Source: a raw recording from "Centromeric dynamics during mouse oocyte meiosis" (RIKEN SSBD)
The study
The collection holds confocal time-lapses of mouse oocytes in meiosis, concerning SUMO, PIAS ligases, Sgo2 and PP2A at centromeres, and centromeric cohesion.

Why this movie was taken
It is one of several recordings of oocytes expressing mEGFP-Rec8f-mCherry-CENP-C, two fluorescent tags at kinetochores joined by what is, by its name, a cleavable Rec8 fragment. Other recordings use a version named as non-cleavable, Rec8f(nc), for comparison. Left panel: fluorescence, a maximum projection of 5 planes 3.9 µm apart; green is mEGFP and magenta mCherry, probably both on the fusion (the archive's colour key seems copied from another set). Right panel: transmitted light, middle plane. Field 35 µm, 0.138 µm per pixel; 165 frames about 2.03 min apart, 0 to 332.7 min. The stage at the first frame is not recorded and no treatment is stated. Jumps of the whole field are probably microscope re-centring. Images are smoothed (gamma 0.8), with one fixed contrast per channel, so a weak channel can show mostly background; bleaching is uncorrected. Two frames are missing and black.
Question the movie was meant to answer (inferred from the construct's name): do the green and magenta signals at kinetochores change relative to each other during meiosis, and if so, when and where?

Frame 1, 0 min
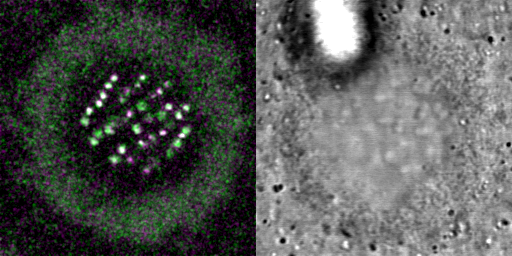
This is a mouse oocyte whose bivalents are held together by Rec8 cohesin. In meiosis I, once the anaphase-promoting complex frees separase from its inhibitors, the protease cuts Rec8 on chromosome arms so that homologs part. Sgo2 and PP2A keep pericentromeric Rec8 dephosphorylated and resistant, so sister chromatids stay joined until meiosis II. The fusion probably acts as a cleavage sensor: CENP-C anchors it at kinetochores, and cutting the Rec8 fragment would release mEGFP while leaving mCherry behind. A selective mEGFP loss would therefore report separase activity at kinetochores, though the sensor may not be protected exactly as native cohesin is.

The sensor now looks largely intact, because most of the roughly 35 kinetochore foci carry both tags. Their uneven balance may reflect noise or focal depth. The foci fill a disc about 14 µm across quite evenly, with neither a hollow centre nor two groups. That number is close to the 40 homologous kinetochores of 20 bivalents, and the arrangement best fits a metaphase I plate seen nearly end-on, the spindle axis lying along the line of sight. Other oocytes of this set look much the same in the minutes before anaphase I.

The plate lies in a round organelle-poor zone, probably the spindle in cross-section, surrounded by a shell of diffuse signal that may be autofluorescence or unbound fusion. Mitochondria are known to surround the layer just outside the meiosis I spindle (PMC6959240). The large bright body beside this zone is probably an oil droplet left by microinjection.

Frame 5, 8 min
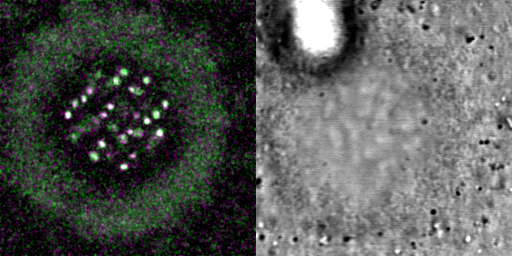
The chromosomes hold their arrangement over these 8 minutes, with no sign of homolog separation or sensor cleavage. The kinetochores still span about 14 µm, and mEGFP remains at most of the foci that carry mCherry, which fits separase still being held inactive, presumably by securin and cyclin B1-Cdk1. Individual kinetochores fade and return within minutes, including a whole row along one edge that blurs at 4 min and is sharp again at 6 min. With planes 3.9 µm apart, that is best read as movement through focus, since cleavage would remove mEGFP alone and irreversibly.

The kinetochores also keep a loose order of roughly parallel rows, suggesting that the spindle already constrains the bivalents, though the frames do not reveal its axis. The diffuse signal forms a persistent shell about 28 µm across around the organelle-poor zone. Mitochondria and ER gather around the meiosis I spindle in mouse oocytes, so this shell may be their autofluorescence or associated fusion protein.

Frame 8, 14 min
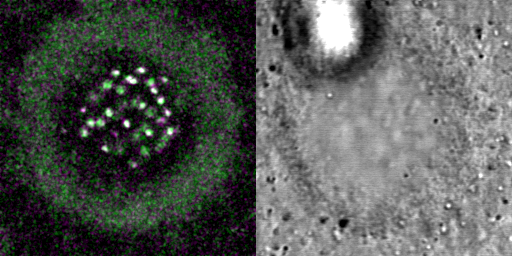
The bivalents are still joined and the sensor is still intact. About 30 kinetochores stay within one disc about 13 to 14 µm across, and the balance of mEGFP to mCherry-CENP-C has not moved since the start, so separase has not begun cutting the sensor. Securin and cyclin B1-Cdk1 presumably still hold it inactive.

Slanting rows remain clear to 12 min, but by 14 min they are harder to trace, so bivalents shift a little relative to one another. Such small movements are expected of homologous kinetochores under tension on a bipolar spindle, although a slight tilt of the plate through the widely spaced planes would also blur the rows. The kinetochores still fill the middle of the disc as well as its edge, which fits a plate viewed end-on and does not suggest a prometaphase belt, where the centre should be empty. The organelle shell keeps its size, so the spindle it surrounds appears unchanged. Metaphase I remains the best fit, with the pole-to-pole axis near the line of sight and therefore hidden.

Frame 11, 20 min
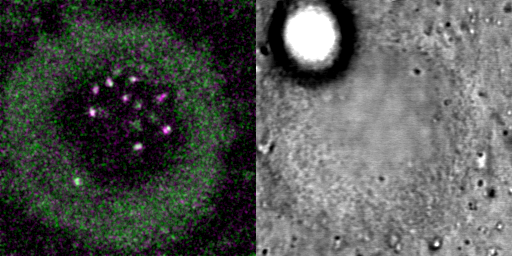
The oocyte is probably entering anaphase I, with homologs moving apart along the line of sight. About 33 kinetochores are visible at 16 min, about 21 at 18 min and only about a dozen at 20 min. Cleavage of the sensor alone would leave mCherry-CENP-C foci in place, so the missing kinetochores must have left the sampled depth. The focal level has also shifted, because the oil droplet becomes sharply outlined and the chromosome-like texture vanishes. A microscope following chromosomes that move toward a pole could produce this, but so could drift.

The sensor supports anaphase. The mEGFP to mCherry balance, steady for 14 min, slips at 16 min and has fallen by about a quarter by 20 min, with mEGFP dimming more than mCherry. This is the direction in which separase pushes the sensor. In another oocyte of this set, whose spindle lay side-on, two kinetochore sets part within minutes and mEGFP drops in the same step. Here the evidence is still early, as depth also changes. One isolated focus carrying both tags appears within the organelle shell at 20 min; it could be a stray kinetochore or a fusion aggregate.

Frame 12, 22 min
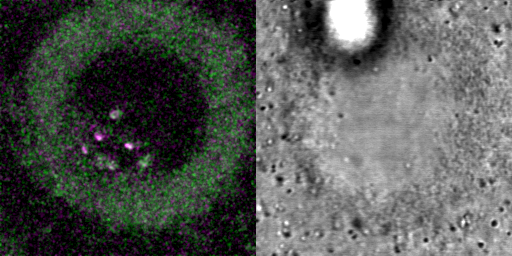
The view now probably passes through the anaphase I spindle between two departing chromosome sets. Only about seven kinetochores remain, clustered along one side of the organelle-poor zone, and the rest of that zone, roughly 19 µm across, is empty although its organelle shell is intact. A lost focus on an unchanged plate could look similar for one frame, but the mEGFP to mCherry balance stays about a quarter below its starting level, which a plain depth change need not cause.

Two or three foci are strongly mCherry-rich while paler neighbours keep mEGFP, as expected if cutting of the sensor is under way and incomplete. The homologs themselves cannot be watched parting, because the spindle axis lies near the line of sight and the five planes span only about 16 µm in depth. The kinetochores seen here may belong to one set, tilted so that part of it lies within the planes. The shell's persistence around a clear centre suggests that the spindle remains in place as the chromosomes leave its middle.

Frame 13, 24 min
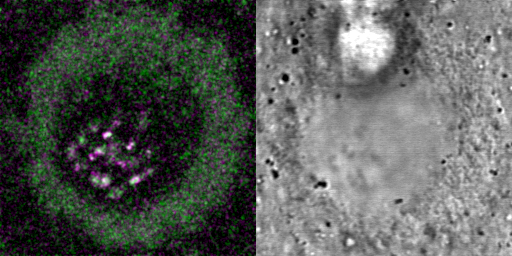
One set of segregated chromosomes has probably come into view. About 18 to 23 kinetochore foci now lie in a group about 11 µm across, compared with about 34 over 14 µm before 18 min. Half of the 40 homologous kinetochores would be 20, one for each dyad pulled to a pole, so the halving fits anaphase I. Faint chromosome-like texture has returned beneath the foci, at a focal level where the oil droplet looks different, so the planes have followed chromosomes to a new depth.

Many bright foci still carry mEGFP with mCherry-CENP-C, but the overall balance has not returned to its starting level and remains about a quarter lower. The sensor is therefore only partly cut so far. The other homolog set is not visible and presumably lies beyond the sampled depth.

The group sits toward one side of the organelle-poor zone. A spindle tilted slightly from the line of sight would displace a poleward set sideways in projection, whereas an unsegregated plate had been near the middle.

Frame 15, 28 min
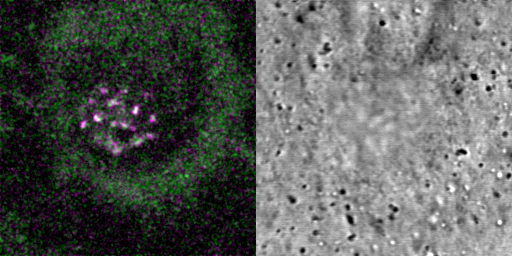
Separase has now clearly been cutting the sensor, and the dyads are drawing together after anaphase I. At 26 min the brightest kinetochores recover their full mCherry-CENP-C signal, yet their mEGFP is only about two thirds of its starting level. By 28 min the mEGFP to mCherry balance is about 0.6 of that at the start, and most foci, not just a few, have moved the same way. Defocus would dim both tags, and the surrounding diffuse signal changes its balance far less. In oocytes of this set carrying the non-cleavable fragment, the balance stays steady through anaphase I.

About 16 to 20 kinetochores form a single group about 10 µm across, close to the 20 dyads of one segregated set. The group is contracting, as chromosomes gather near a pole in late anaphase. The oil droplet has faded and the organelle shell is fainter, consistent with the planes having followed this set in depth. Its off-centre position in the clear zone fits a spindle tilted from the line of sight. The cut is incomplete: mEGFP remains at many foci, perhaps on protected sensor.

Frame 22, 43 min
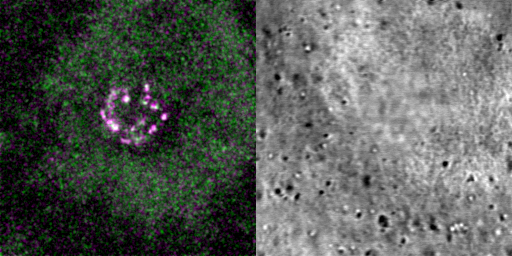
The dyads have gathered into a ring as meiosis I ends, and the sensor is at its most cut. Kinetochores fill the group at 30 min, but its middle has thinned, and by 41 to 43 min most of the 16 to 20 foci lie on an incomplete ring about 8.5 µm across. Chromosomes moving to a pole could gather around the edge of the remaining central spindle, giving a ring when seen end-on. A prometaphase I belt looks similar, but it would not follow a halving of kinetochore number and a loss of mEGFP.

From about 32 to 43 min the mEGFP to mCherry balance lies near 0.6, roughly half its starting value, and more than four in five foci favour mCherry. mCherry-CENP-C remains bright, so the fusion is still anchored while much of its mEGFP end has gone. This kinetochore-wide and sustained shift fits separase cleavage; bleaching of mEGFP is unlikely, since the balance had been level for 14 min before the drop. mEGFP persists on several foci, so some sensor escaped or has been replaced.

The diffuse cytoplasmic signal reaches closer to the kinetochores, through organelle movement or a depth change.

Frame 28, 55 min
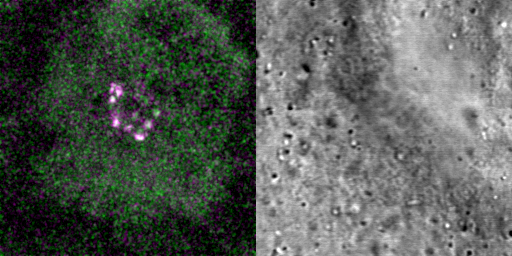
The separated dyads hold their ring while the sensor stays depleted of mEGFP. The kinetochores keep a ring-like arrangement through 47 min, show only a one-sided arc at 49 and 53 min, and form an incomplete ring again at 51 and 55 min. Such quick returns fit a tilted ring moving in and out of the sampled planes better than chromosomes leaving and rejoining it. A few foci lie inside the ring at 45 to 51 min.

The ring now spans roughly 7.5 to 8 µm, down from 8.5 µm, so the dyads have probably drawn together a little further. Compaction of the segregated set is expected in telophase I. A different slice through it could also contribute.

The mEGFP to mCherry balance is about 0.66 to 0.8, still well below its starting value, so the loss at 43 min has lasted even though mEGFP is visible on many bright kinetochores. The slight upward drift may mean that separase activity has ended and intact sensor is beginning to replace the cut form, but scatter between frames is too large to be sure.

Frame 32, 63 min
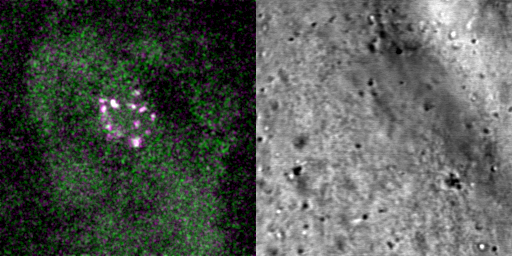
The dyads remain in a compact ring beside what is probably the remnant of the meiosis I spindle. The kinetochores surround a sparsely occupied centre through 61 to 63 min, when foci line most of the circumference, about 7.5 µm across. About 11 to 15 foci are resolved, fewer than the 20 dyads of one set, because close kinetochores overlap. In other mouse oocytes, completion of meiosis I takes about 40 min and is followed by interkinesis of similar length (PMC6680117), which suits this stage.

At 61 min a smooth, granule-free zone beside the ring excludes both tags. It lies between the kinetochores and a boundary that looks like the cell surface, and a similar zone separates the chromosomes from the polar-body side in another oocyte of this set. It is therefore probably the organelle-free central spindle left between the parted chromosomes rather than the oil droplet. The second chromosome set and the polar body are not seen.

The mEGFP to mCherry balance stays at about 0.7 to 0.75, still reduced at most kinetochores. Separase has cut much of the sensor, but not all.

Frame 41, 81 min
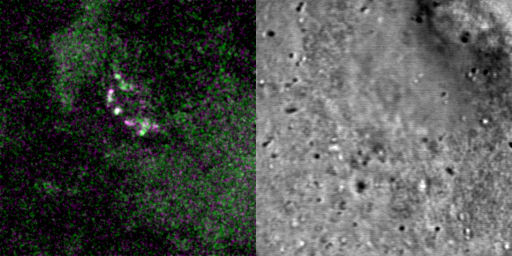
The kinetochores are regaining mEGFP while the dyads stay in a ring between the two meiotic divisions. The mEGFP to mCherry balance climbs from about 0.75 near 60 min to about 0.9 at 65 to 73 min and to about 1.0 to 1.1 by 77 to 81 min. mEGFP at the brightest foci rises as mCherry falls, so bleaching of mCherry alone does not explain it. A cut molecule cannot regain its mEGFP; newly made or freely diffusing intact fusion is probably replacing cut fusion now that separase is being inhibited again. Separase is known to be re-inhibited after meiosis I, chiefly by cyclin B1-Cdk1 (PMC12436617).

Kinetochores form a nearly complete ring, with few foci inside, at 65, 69, 75 and 77 min, and at 65 min transmitted light shows a faint rosette of chromosome-like lumps at the same place. At 73 min only one side was visible, yet the ring was back by 75 min, so the similar arc at 81 min probably reflects tilt or depth. The ring spans about 7.5 to 9 µm.

A straight boundary that may be the oocyte surface lies about 15 to 18 µm from the ring, so this set appears to sit near the cortex. The diffuse cytoplasmic signal becomes patchier on one side of it.

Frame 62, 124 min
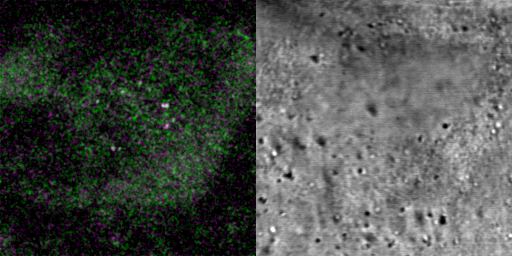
The dyads are leaving the compact ring, probably as interkinesis gives way to prometaphase II. The kinetochores form a broken ring about 8 µm across at 89 min, loosen into irregular clusters at 95 and 101 min, and by 110 min lie as about 20 separate foci over roughly 13 by 8 µm. In other mouse oocytes, prometaphase II starts with dyads becoming individual again about 80 min after anaphase I begins and lasts about 70 min (PMC6680117); this loosening comes at a similar interval. A new spindle could be spreading the dyads, though microtubules are unlabelled.

Kinetochore signals also dim in both tags: between about 80 and 110 min mCherry-CENP-C drops by more than a third. Sister kinetochores pulling apart would split each focus in two and make it fainter, while depth, bleaching or loss of fusion could add to this.

At 124 min only a handful of foci remain, probably because of depth: they fade in both tags together, and diffuse cytoplasmic signal fills the area that was clear at 110 min.

The mEGFP to mCherry balance has returned to about its starting level, with more scatter between dim foci, so there is no new cleavage.

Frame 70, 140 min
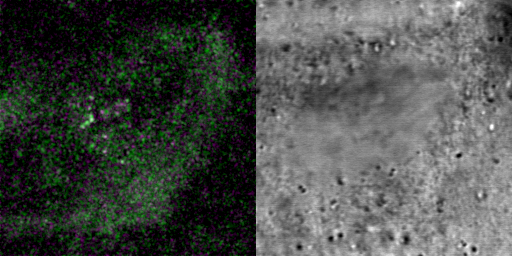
The dyads are probably congressing on a new meiosis II spindle, now inside an elongated clear zone. Kinetochores reappear at 126 min, confirming that their near-absence at 124 min was a depth effect. In transmitted light, the smooth, granule-poor zone around them measures roughly 22 by 13 µm by 140 min, with the diffuse organelle signal bordering it. Spindle microtubules are known to exclude large organelles, so this fits a bipolar spindle with its axis turned toward the image plane, though the microtubules themselves are unlabelled.

Kinetochores extend about 15 µm along this zone at 126 min but only 6 to 9 µm at 140 min, near its middle. Dyads may be congressing, at about the time prometaphase II would be expected after anaphase I. The spread varies between frames and few foci are sampled, so I would not call this a metaphase plate.

Three mCherry-rich foci stand out at 132 min, yet at 140 min the brightest cluster is rich in mEGFP. The average balance stays at about its recovered level, so there is no sign of a second round of cleavage, and separase is presumably inhibited again.

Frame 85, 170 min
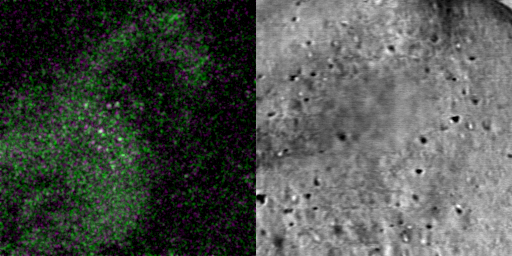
The dyads remain one population near the middle of the probable meiosis II spindle, nearing alignment. About 8 to 15 kinetochores stay clearly visible over roughly 5 to 10 µm. At 170 min they lie in a loose band about 8 µm long, running roughly across the long axis of the clear zone. That is how congressing dyads would line up, with sister kinetochores facing opposite poles, but the band is absent or unclear in earlier frames and too few kinetochores are sampled to call metaphase II.

The smooth, organelle-poor zone is broad at 166 min. By 170 min organelle signal covers one side of the kinetochores, leaving a clear pocket on the other, probably because the spindle is tilted through the sampled planes. A curved edge, perhaps the oocyte surface, appears about 25 µm from the kinetochores, beyond this pocket. A second boundary runs roughly parallel to the spindle, about 15 µm away. If that is cortex, the spindle lies alongside it, as meiosis II spindles are known to do.

Several kinetochores are rich in mEGFP at 166 min, and the brightest at 170 min carry both tags beside mCherry-rich neighbours. The sensor therefore stays largely uncut, as expected while separase is inhibited before fertilisation.

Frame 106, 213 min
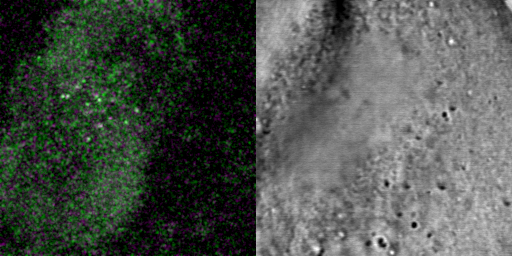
The dyads now look congressed on a meiosis II spindle seen largely side-on, so the loose band at 170 min was probably an early metaphase II array. At 185 and 191 min about a dozen or more kinetochores form a band roughly 10 by 5 to 8 µm across the middle of the elongated clear zone, with organelle-poor pockets on both sides. Those pockets are probably the two half-spindles. The band's thickness fits sister kinetochores pulled toward opposite poles while pericentromeric cohesin still joins the chromatids. Sister kinetochores are known to lie clearly apart by metaphase II (PMC8629431), though I cannot pair individual foci reliably.

The sparser foci at 199 to 213 min are not evidence of anaphase II: granular cytoplasm replaces the clear zone at 207 min, but the zone is back at 213 min, so depth changed. The remaining kinetochores still lie mainly across the axis, which has tilted slightly.

Bright kinetochores retain mEGFP, with no drop in the average balance, so separase appears inhibited. One presumed oocyte edge remains about 25 µm away, but a nearer boundary, roughly 10 to 15 µm to the side, runs along the spindle and may be the cortex.

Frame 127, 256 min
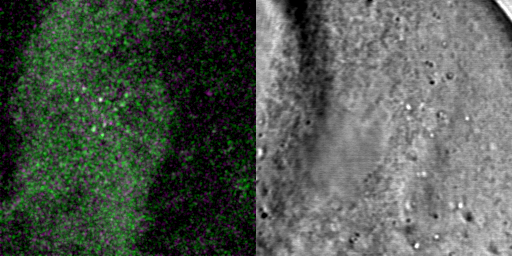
The dyads stay congressed in a sustained metaphase II-like state, with no visible anaphase II. From 219 to 247 min roughly ten or more kinetochores keep forming a band about 8 to 11 µm long across the middle of the clear zone. Faint chromosome-like lumps lie at the same level in transmitted light at 247 min. The clear zone, probably the spindle, is about 25 by 12 µm at 227 min, and its long axis seems to turn gradually with the surrounding cytoplasm while the band stays across it.

Granules covering one half-spindle at 235 and 256 min do not mean it collapsed, since the zone was restored at 241 min and a tilted spindle would leave the focal plane this way. The sparser foci at 256 min are probably also a depth effect.

mEGFP persists on the brightest kinetochores through 256 min. Mouse oocytes normally wait at metaphase II for fertilisation with separase inhibited (PMC12436617), and the unchanged band and sensor fit that arrest. One oocyte edge stays about 22 to 25 µm away, while the boundary alongside the spindle remains closer.

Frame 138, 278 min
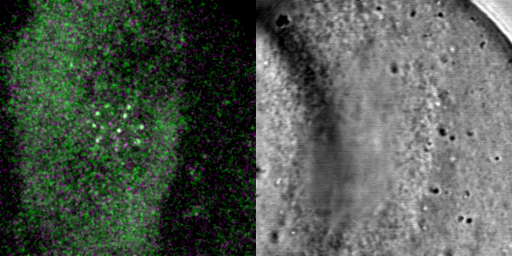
The dyads remain congressed and joined midway along the meiosis II spindle, and the sparse foci at 256 min did prove to be a depth effect. Roughly 15 to 20 kinetochores return from 260 to 270 min, in a band about 8 to 11 µm across the spindle and 5 to 8 µm along its axis. In several frames they form loose tiers a few micrometres apart, as expected if sister kinetochores are pulled toward opposite poles while pericentromeric cohesin holds the chromatids, though I cannot pair them securely. The tiers do not keep moving apart over these 22 minutes, which argues against anaphase II.

The clear zone reopens to about 25 by 11 µm, with faint chromosome-like lumps midway along it from 264 to 270 min, so both half-spindles appear intact. By 278 min fewer foci remain, but the brightest still carry mEGFP with mCherry-CENP-C. Separase therefore seems inhibited; the few mCherry-rich foci are scattered and inconsistent. One presumed oocyte edge stays about 22 to 24 µm away. A dark-shadowed boundary lies closer along the spindle's flank and may mark cortex or a neighbouring polar body.

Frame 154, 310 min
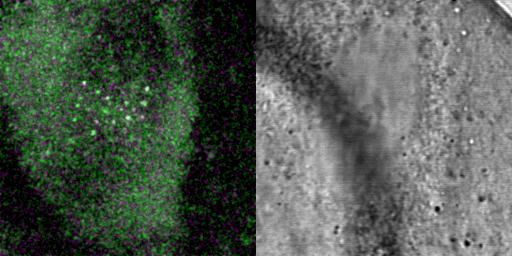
The dyads remain congressed midway along the spindle, still joined, with no sign of anaphase II by 310 min. About 10 to 20 kinetochores stay visible in a band about 8 to 12 µm across the spindle. The band looks thinnest along the axis at 300 and 304 min, about 4 to 5 µm, and is roughly 7 to 8 µm deep again at 310 min. This could be dyads oscillating under tension or a changing slice through a tilted plate; either way, the kinetochores do not split into two sets that keep separating.

Several foci lean toward mCherry at 284 min, but dual-tagged and mEGFP-rich foci are common again by 304 to 310 min, unlike the kinetochore-wide shift that accompanied anaphase I. Separase therefore seems restrained, probably because metaphase II arrest keeps securin and cyclin B1-Cdk1 high.

Granules cover one half-spindle at 300 min, and its clear pocket returns by 304 min, so it was only out of focus. The dark oblique band is probably the out-of-focus shadow of a nearby boundary, perhaps the cortex or polar body, and not chromatin. The oocyte edge on the other side stays about 22 to 23 µm away.

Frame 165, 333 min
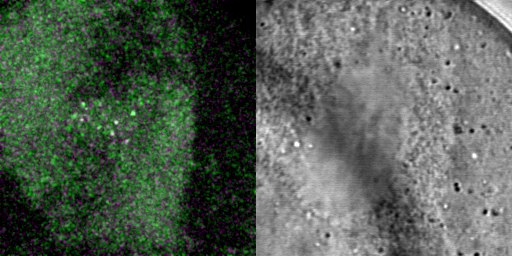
The recording ends with sister chromatids still joined and congressed, so this oocyte appears to be waiting in metaphase II and has not entered anaphase II by 333 min. Roughly 15 kinetochores form a band about 8 to 10 µm across the spindle at 318 min. It is 4 to 7 µm deep along the axis in several frames, without a steady increase that would mark sisters parting. Only about eight clear foci remain at 333 min, dimmed in both tags, so depth and bleaching explain this better than cleavage.

The brightest kinetochores still carry mEGFP, some strongly, so the sensor that was partly cut in anaphase I is again largely intact and separase probably stays inhibited. The diffuse signal around the spindle has about doubled since 130 min in both tags at a constant balance. Accumulating fusion or denser organelles could cause this.

One half-spindle is clear at 318 min and partly covered by granules afterwards, as a tilted spindle would be. At 318 min the oocyte surface seems to curve around its far end, perhaps within 10 µm, and another boundary flanks the spindle. Both suggest a cortical spindle, as expected at metaphase II, despite an edge 22 to 23 µm away on one side.

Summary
In meiosis I, separase cuts Rec8 cohesin on chromosome arms so that homologs part, while Sgo2-PP2A protects pericentromeric Rec8 and keeps sisters joined. This oocyte appears to pass from metaphase I to metaphase II. From 0 to 16 min about 34 kinetochores fill a disc 14 µm across inside a round organelle shell, best read as a metaphase I plate seen end-on. Anaphase I probably begins at 16 to 20 min along the line of sight: most kinetochores leave the planes, the clear zone is almost empty at 22 min, and from 24 min a single group of about 20 is followed, while mEGFP falls. That group contracts to about 10 µm at 28 min and forms a ring 7 to 9 µm across from about 41 to 81 min. The ring loosens by 95 to 110 min, an elongated clear zone, probably the meiosis II spindle, appears by 140 min, and a kinetochore band crosses it from about 185 min to the end without splitting. The parting of homologs and the polar body are not seen directly; number, timing and sensor carry the inference. Sparse views at 124 and 256 min were reversible depth effects.

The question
The movie answers it: mEGFP falls relative to mCherry at kinetochores at anaphase I. The balance is steady at about 1.16 (arbitrary display units) to 14 min, slips to 0.9 by 20 to 24 min, 0.7 by 28 min and 0.6 at 31 to 45 min, so about half is lost. At 26 min mCherry is back at its starting brightness but mEGFP is at two thirds. Most foci shift, while the cytoplasm's balance falls by only about a tenth, so depth and bleaching are poor explanations. In two other Rec8f oocytes that divided visibly the balance also fell at anaphase I, to about 0.4 in one and 0.8 in the other; in two Rec8f(nc) oocytes it did not, nor did it in a Rec8f oocyte that never divided. The balance here recovers to about 1.0 by 80 min and then stays at about 1.2, noisily, through metaphase II. This fits a burst of separase activity in anaphase I and its inhibition afterwards. Some foci are saturated early, and the numbers come from display-scaled images, so the size of the fall is approximate.

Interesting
1. The balance recovers after meiosis I, and mEGFP itself rises from about 60 to 80 min. Intact fusion may replace cut fusion once separase is inhibited. I am confident of the recovery, less of its source. Blocking translation, or FRAP and photoconversion of the sensor, would separate new synthesis from exchange.

2. Cutting is incomplete: about half of the mEGFP remains. Sgo2-PP2A may protect part of the sensor, or exchange may refill it. I am moderately confident that it is partial. Depleting Sgo2, or removing its PP2A binding, should deepen the loss if protection is the cause.

3. Dyads form a ring after anaphase I, and their kinetochores then dim, with mCherry falling by more than half from about 40 to 110 min. Ring formation around the old central spindle, followed by sister kinetochores coming apart, could explain both, but bleaching and depth contribute. I am confident of the ring and the dimming, not of the cause. Labelled tubulin and chromatin, finer z-sections and a stable CENP-C reference would test this.

